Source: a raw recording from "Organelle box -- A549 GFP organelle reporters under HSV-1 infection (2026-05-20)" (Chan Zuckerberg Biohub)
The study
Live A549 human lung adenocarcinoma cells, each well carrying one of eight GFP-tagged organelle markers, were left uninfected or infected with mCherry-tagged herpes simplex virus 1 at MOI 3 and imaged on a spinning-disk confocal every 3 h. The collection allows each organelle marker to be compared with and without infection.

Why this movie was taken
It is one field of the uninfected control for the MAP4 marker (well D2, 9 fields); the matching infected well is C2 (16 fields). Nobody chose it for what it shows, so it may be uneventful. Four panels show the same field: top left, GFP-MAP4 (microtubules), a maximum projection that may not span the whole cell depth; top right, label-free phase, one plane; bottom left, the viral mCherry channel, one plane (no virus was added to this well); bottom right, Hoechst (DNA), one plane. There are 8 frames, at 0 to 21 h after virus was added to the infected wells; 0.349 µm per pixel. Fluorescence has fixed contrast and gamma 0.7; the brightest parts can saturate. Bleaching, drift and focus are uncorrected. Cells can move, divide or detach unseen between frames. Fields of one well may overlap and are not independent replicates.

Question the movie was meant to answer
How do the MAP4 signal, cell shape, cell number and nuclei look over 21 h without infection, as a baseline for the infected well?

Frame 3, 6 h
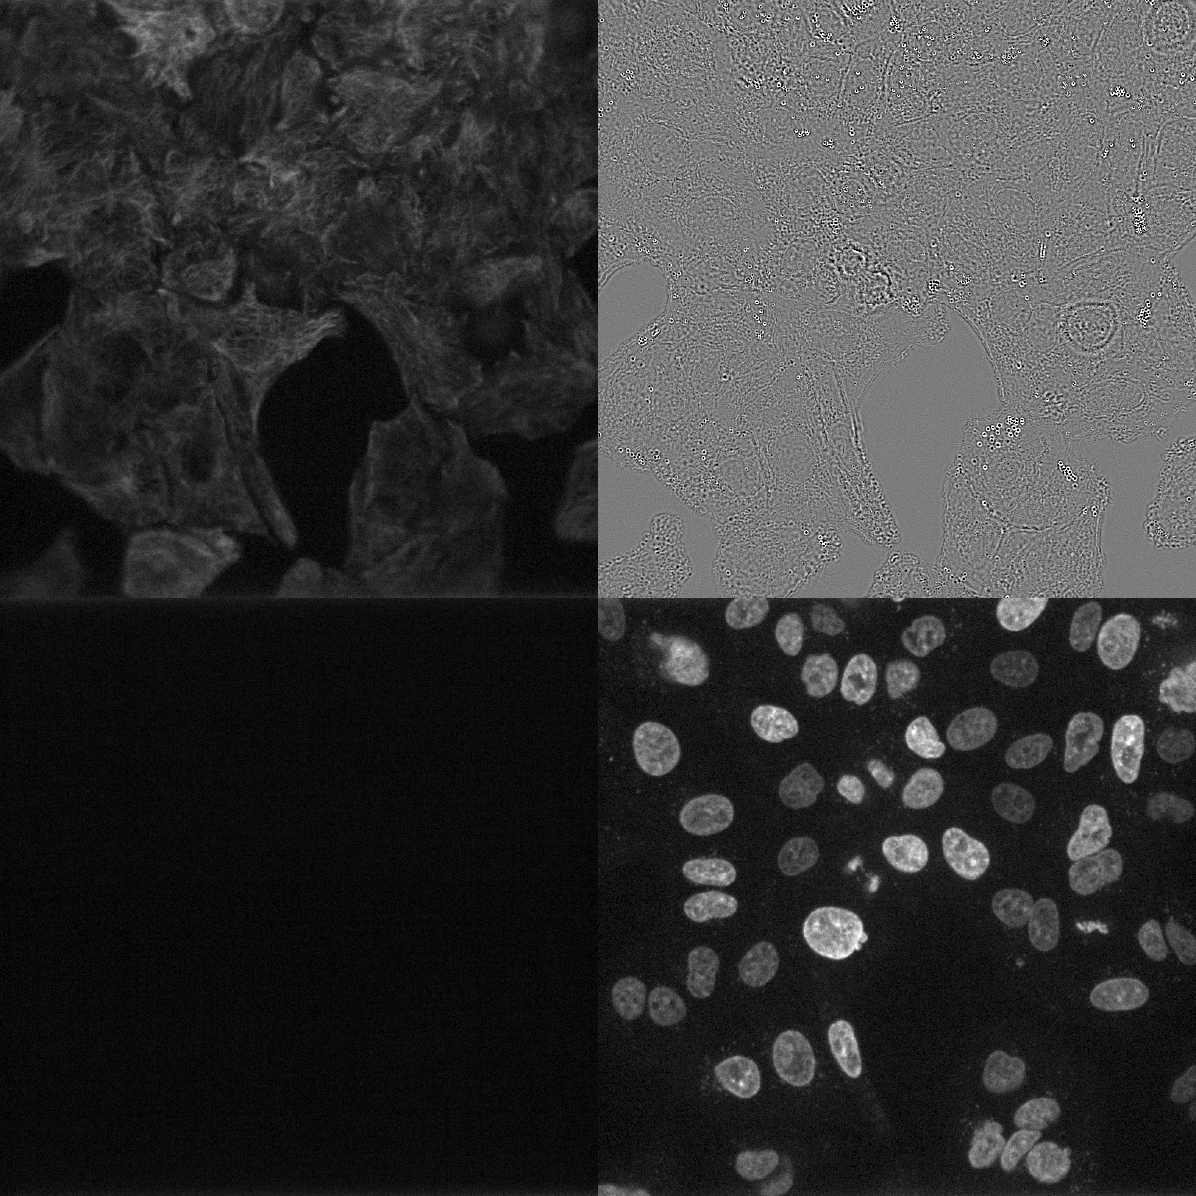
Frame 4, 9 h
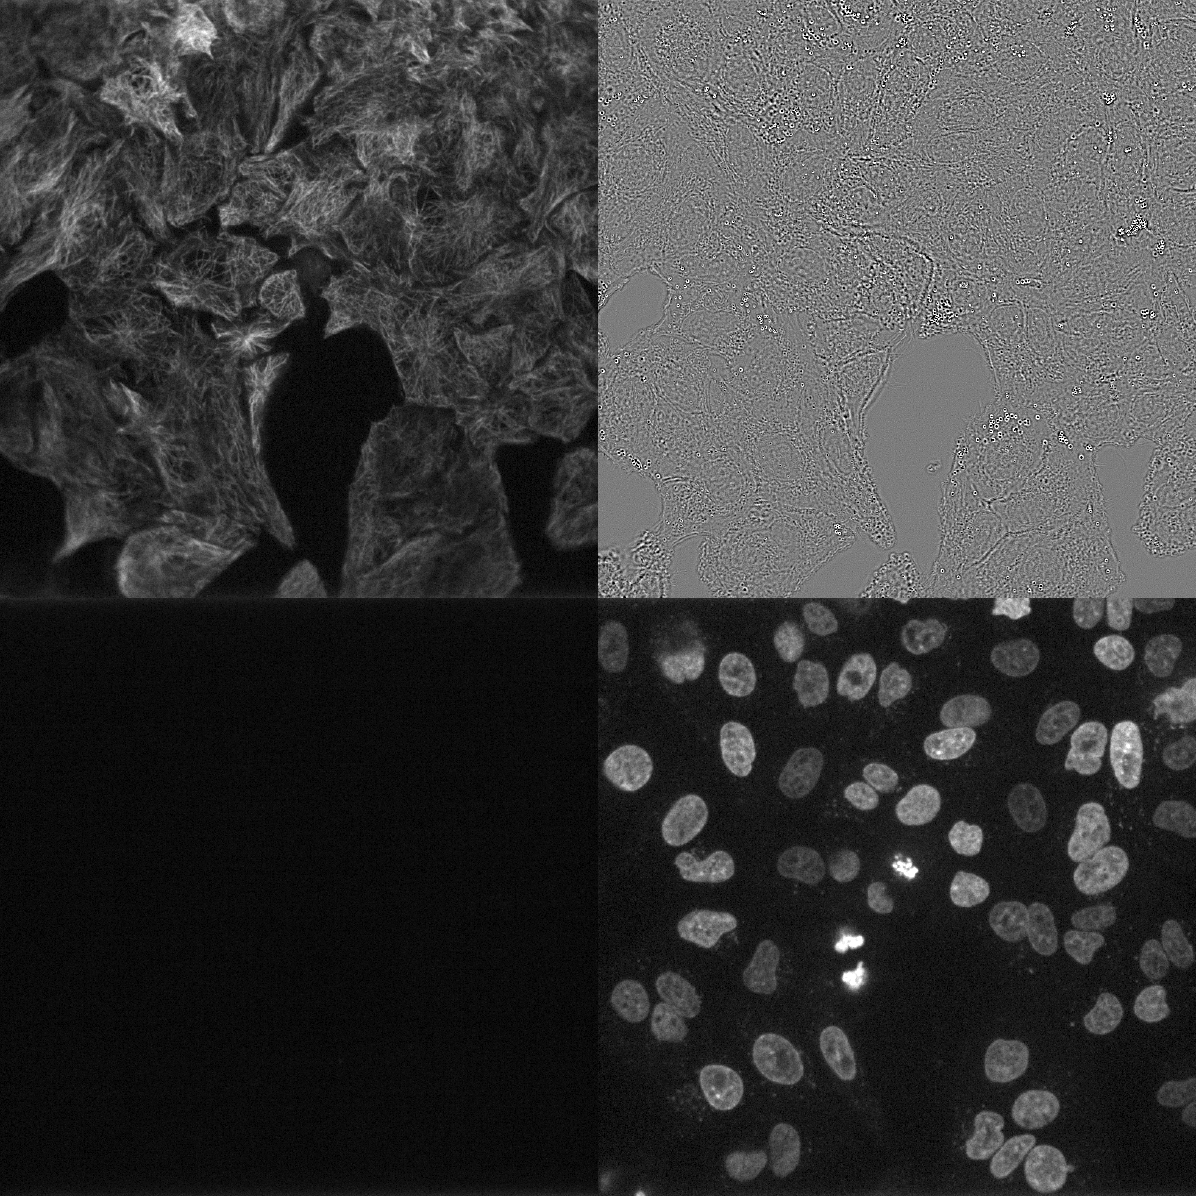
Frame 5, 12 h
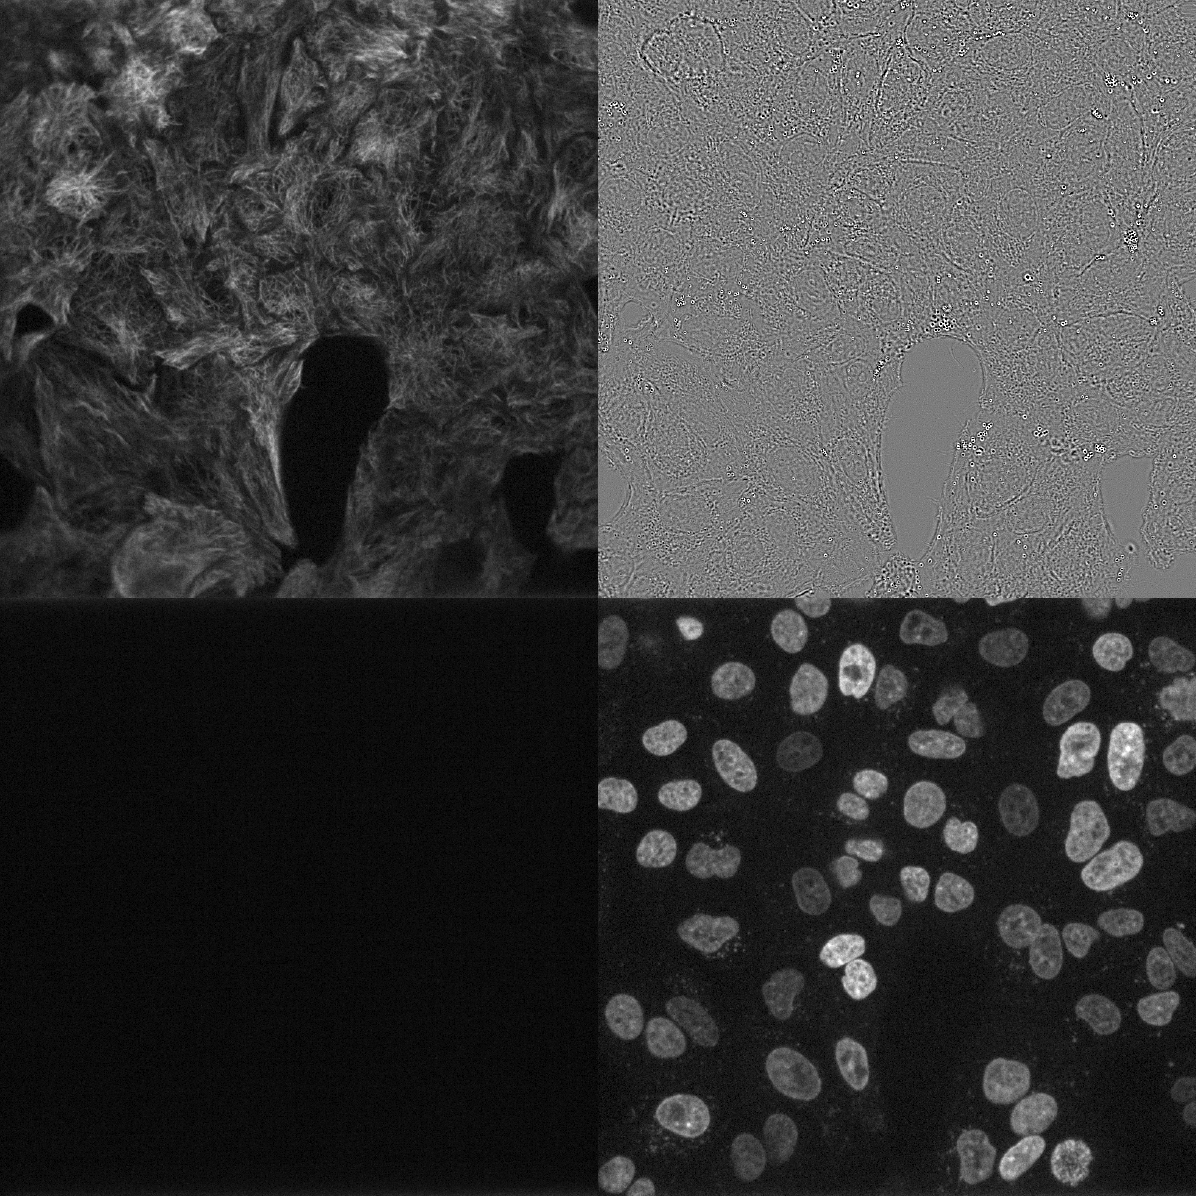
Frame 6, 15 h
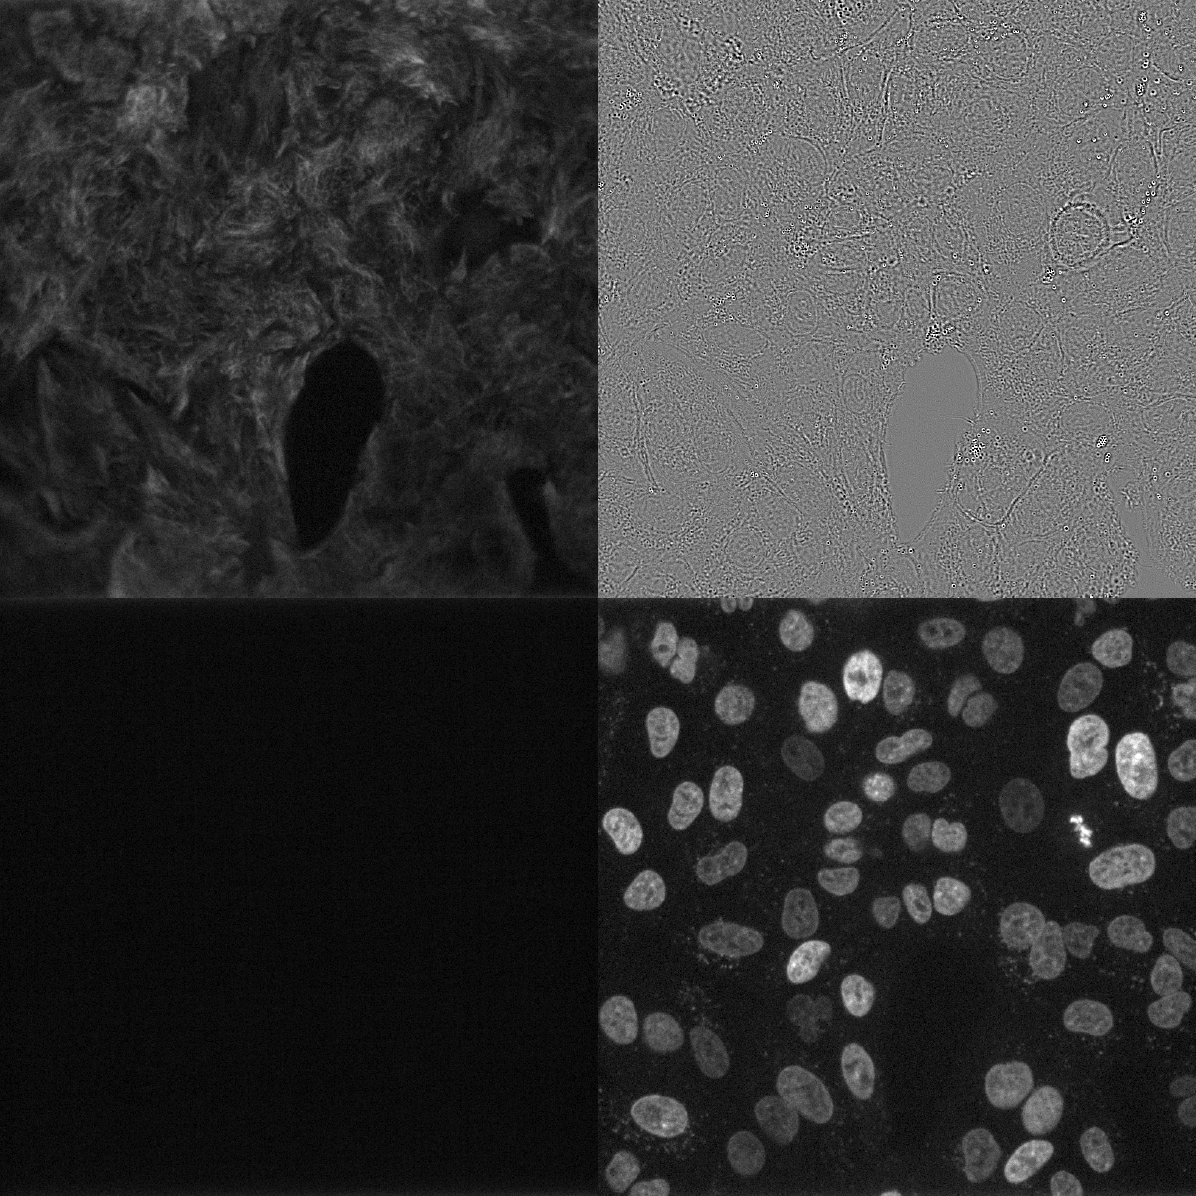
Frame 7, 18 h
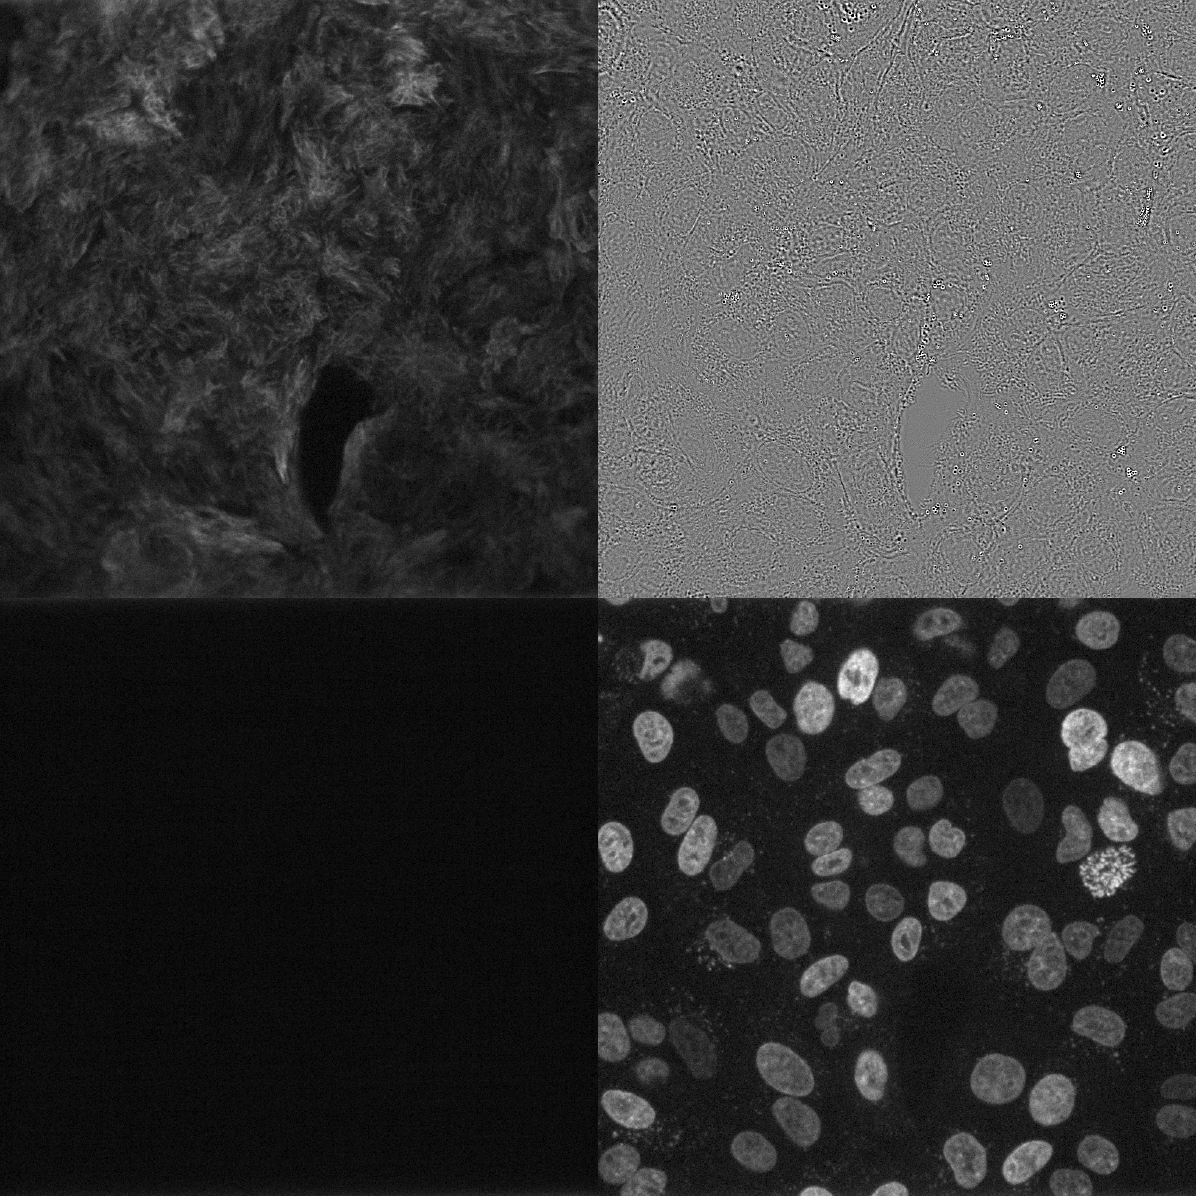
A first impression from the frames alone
Long-lived nuclear pair replaced by one branched mitotic chromosome mass: probable binucleate cell entering an aberrant mitosis. Seen: two touching or overlapping nuclei can be followed from 6 h to 18 h (probably also at 0 h). At 21 h one condensed mass with several arms replaces both, inside a rounded phase outline with a round MAP4 haze and fine lines across the bay. Known: a binucleate cell usually carries extra centrosomes, and its two chromosome sets mix at nuclear envelope breakdown, which can give a multipolar figure. Inference: this uninfected A549 cell was binucleate and may be forming a multipolar spindle. An ordinary prometaphase has a less branched outline, but a tilted plate or one optical plane could also look like this. Virus-induced fusion and virus-induced mitotic defects are excluded as causes here, so similar figures in the infected well need care.

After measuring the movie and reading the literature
Two touching nuclei replaced by one branched mitosis
In one uninfected cell culture field, two touching nuclei were replaced, within a 3-hour gap, by a single branched mass of condensed chromosomes in one unusually large rounded cell, which is most easily explained by one cell with two nuclei starting to divide, perhaps towards more than two poles.

The tests that would decide this cannot be run here: there is no membrane label, no centrosome label and no frame after 21 h. What follows concerns 1 cell.

The observation holds. Two touching nuclei at the right of the bay are seen in all five frames from 6 to 18 h; 3 h is out of focus and the 0 h match is only likely. At 21 h the site holds one condensed mass with four ends in one rounded cell with retraction fibres. It was the least compact mitotic figure measured in four control fields, solidity 0.54 against 0.72 or more.

Evidence for one two-nucleus cell is indirect. The 21 h outline is about 612 µm2, against 227-359 µm2 for four other mitotic cells, from hand-read outlines. Neighbours are accounted for: a prophase nucleus above gives way to two nuclei, two large nuclei below to four small ones, and no partner nucleus is left over. At 9 h one MAP4 array lies below the nuclear junction, though a projection could overlay two cells.

Several results went against this reading. Of 15 close pairs followed in four control fields, only this one became a single branched mass, and in at least four others one member divided alone, so close pairs are often separate cells. A phase line runs between the nuclei at 9-18 h; it stops at their contact, so I read it as nuclear edges. The Hoechst sum drops from 741 to 378 from pair to mass; another nucleus shows a similar fall, so this does not decide. The earlier Hoechst rise in both nuclei is not evidence of shared S phase, because 7 of 17 tracked nuclei rose as much and others fell by half.

Multipolarity is a coin toss. Hoechst is one plane, so a tilted or bent plate could look branched, and an odd ring in another field was followed by two ordinary nuclei. I give 78% to a two-nucleus cell entering one mitosis, and 50% to multipolar given that. The main rival, at 17%, is two neighbouring cells with one nucleus lost from view.

mCherry is at background and no virus was added, so infection is not the cause. Why there were two nuclei is unknown.

No paper comes with the record. The route is well known: binucleate cells usually enter mitosis and divide in two or more, depending on line. PMC5355243 is nearest; what remains is one unconfirmed example in untreated A549. The practical use is a caution: irregular mitoses in the infected well need counted controls before the virus is blamed.

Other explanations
1. Two neighbouring cells, one mitotic, the other's nucleus moved, pushed out of the plane or mistaken for another cell's daughter (about 17%). For: at least 4 of 15 close pairs divide independently; internuclear phase line; halved Hoechst sum; single-plane Hoechst. Against: no spare nucleus found, large outline.
2. Two adjacent cells both mitotic with abutting masses (about 2%). Against: one outline, continuous mass.
3. One multilobed nucleus joined out of plane (about 2%). Against: two smooth ovals that change position relative to each other.
4. Two-nucleus cell with a transient prometaphase or a tilted or bent bipolar plate (about half of the main explanation). For: one plane, no resolved poles; an open ring in D_2_8 at 15 h looked odd and was followed by two ordinary nuclei. Against: four ends, solidity 0.54.
5. Dying nucleus (about 1%). Against: chromosome texture, intact cell with retraction fibres.
6. Imaging or processing. Hoechst is a single plane with no averaging: a plane cut through a tilted plate could create or exaggerate the arms, and could hide a nucleus. MAP4 is a maximum projection, so the single array at 9 h could overlay two cells. The 3 h sampling hides the transition. Splicing or defocus is unlikely at 18-21 h, where neighbours stay sharp and consistent.

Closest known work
Nearest opened: PMC5355243. Live imaging of HBEC and MeT5A; binucleate cells from failed cytokinesis enter one mitosis and divide in two or three; untreated HBEC show 0.92% binucleation per division. Same: a two-nucleus cell enters one mitosis. Differs: asbestos, other lines, outcome followed. What is left as new: at most one unconfirmed example in untreated A549.
PMC3208627 (opened): 86-91% of cytochalasin-induced binucleate HCT116, H1299 and HeLa cells enter mitosis; abstract reports more multipolar mitosis with p53 loss. Drug-induced; no A549 passage returned.
PMC11287020 (opened): bipolar mitosis after genome doubling ranges from about 10% (HeLa) to 80% (RPE1). Induced; no A549 passage returned.
Abstracts only: PMC6721694, PMC7250578, PMC5438690.

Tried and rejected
Whole-field Hoechst thresholding failed at the blurred 3 h frame; local thresholding replaced it. Synchronous S phase from Hoechst growth: withdrawn, since 7 of 17 tracked nuclei rose as much and others fell by half without dividing. DNA conservation from pair to mass: came out about half, and is not decisive. My earlier statement that the followed pairs in other fields stayed in interphase was wrong: several had one dividing member. D_2_8 ring as a second aberrant case: rejected. Lower pair as hiding place of a missing nucleus: four small daughters of two mothers fits better. Counting poles in MAP4 failed.

